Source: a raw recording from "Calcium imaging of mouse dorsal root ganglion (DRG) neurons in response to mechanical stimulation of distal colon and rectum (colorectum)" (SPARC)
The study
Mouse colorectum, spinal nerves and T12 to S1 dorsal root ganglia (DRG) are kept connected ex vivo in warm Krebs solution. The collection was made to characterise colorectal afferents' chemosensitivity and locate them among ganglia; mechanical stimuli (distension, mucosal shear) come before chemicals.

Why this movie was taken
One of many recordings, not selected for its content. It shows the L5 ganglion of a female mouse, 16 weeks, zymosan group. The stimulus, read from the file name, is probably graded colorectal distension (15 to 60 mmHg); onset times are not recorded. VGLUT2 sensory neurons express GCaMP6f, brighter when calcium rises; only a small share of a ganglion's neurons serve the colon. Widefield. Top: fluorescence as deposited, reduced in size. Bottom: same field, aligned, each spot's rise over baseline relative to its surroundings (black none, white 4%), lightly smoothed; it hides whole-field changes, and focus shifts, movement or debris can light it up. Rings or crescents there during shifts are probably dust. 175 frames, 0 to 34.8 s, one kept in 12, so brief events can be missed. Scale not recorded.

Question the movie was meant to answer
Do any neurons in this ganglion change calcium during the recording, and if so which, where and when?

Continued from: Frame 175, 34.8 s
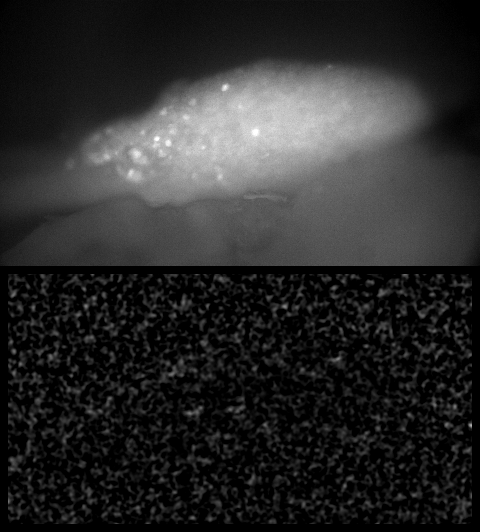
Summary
The L5 ganglion holds the cell bodies of sensory neurons. Most of them serve the hindlimb, and few serve the colorectum: in a comparable preparation only 0.9% of 791 colorectal afferents lay in L5, all high-threshold (PMC6513768). Spikes that reach a soma from a stretched gut would admit calcium and brighten GCaMP6f within a fraction of a second, with a slower decay.

Here no neuron shows a secure calcium transient. A bath particle flared at the margin from about 12 s, slid along the edge until 16.6 s, then drifted over the ganglion as a dark patch.

The ganglion itself was pulled toward the bath four times, at 6.8, 13.4, 19.8 and 26.4 s. Each hold lasted nearly 5 s, and the displacement grew from about a quarter of a bright soma's width to two thirds, one and 1.7 widths, with a recoil after each. The published protocol uses 5 s steps of 15, 30, 45 and 60 mmHg, so these pulls probably mark the distension steps. Small spots on several somata grew with the pulls, together with tissue edges and dust patterns, and fell with each recoil.

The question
The movie answers partly: no neuron shows a secure calcium change. The best candidates are the tip soma, parts of the tapered cluster and the lower-margin soma, lit at 20.0–24.6 s and 26.4–31.0 s and faintly by 17–18 s. In the tip and lower-margin somata the centre brightens while the total excess light stays within about 3%, which is sharper focus rather than calcium; a bright soma in the cluster gains about 5% at the last step and is less certain. The faint dot in the broad part holds a steady level until the dark particle covers it at about 18.6 s, so it is ordinary glow and not a response.

The strength of this negative varies. Artificial 5% transients added to the ganglion were all recovered while the tissue lay still, but most were lost at the third and fourth onsets, when high-threshold afferents should fire; 10% transients were recovered at the third onset and two thirds of them at the fourth. Sampling gaps, out-of-focus cells and the clipped centres of the brightest somata also prevent calling L5 unresponsive.

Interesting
1. The ganglion shows four step-hold-recoil displacements of rising size. Another distension recording of this ganglion repeats the staircase, whereas a mucosal-shear recording shows only rapid jitter, so graded distension pulling through the spinal nerve is the best explanation. Handling or a pump in the line is less likely. The movement is certain, its cause probable. Record pressure alongside the ganglion, then repeat with the nerve slackened or cut.

2. Bright somata cluster at the tapered end. They may lie nearer the surface or focal plane, express more GCaMP6f, or hold high calcium after damage near a nerve entry. The pattern is clear, its meaning uncertain. Volumetric imaging, a calcium-independent co-label, a viability dye and a final depolarisation with high potassium would separate these.

3. No spontaneous or clearly evoked transients appear, although intracolonic zymosan heightens responses to distension in mice (PMC6288476). L5 may contain few colorectal neurons, those present may lie out of focus, or sensitisation may not reach this ganglion. Confidence is low from 35 s in one ganglion. Longer recordings in L6–S1 and controls, with retrogradely labelled colorectal neurons and refocusing during each step, would test this.

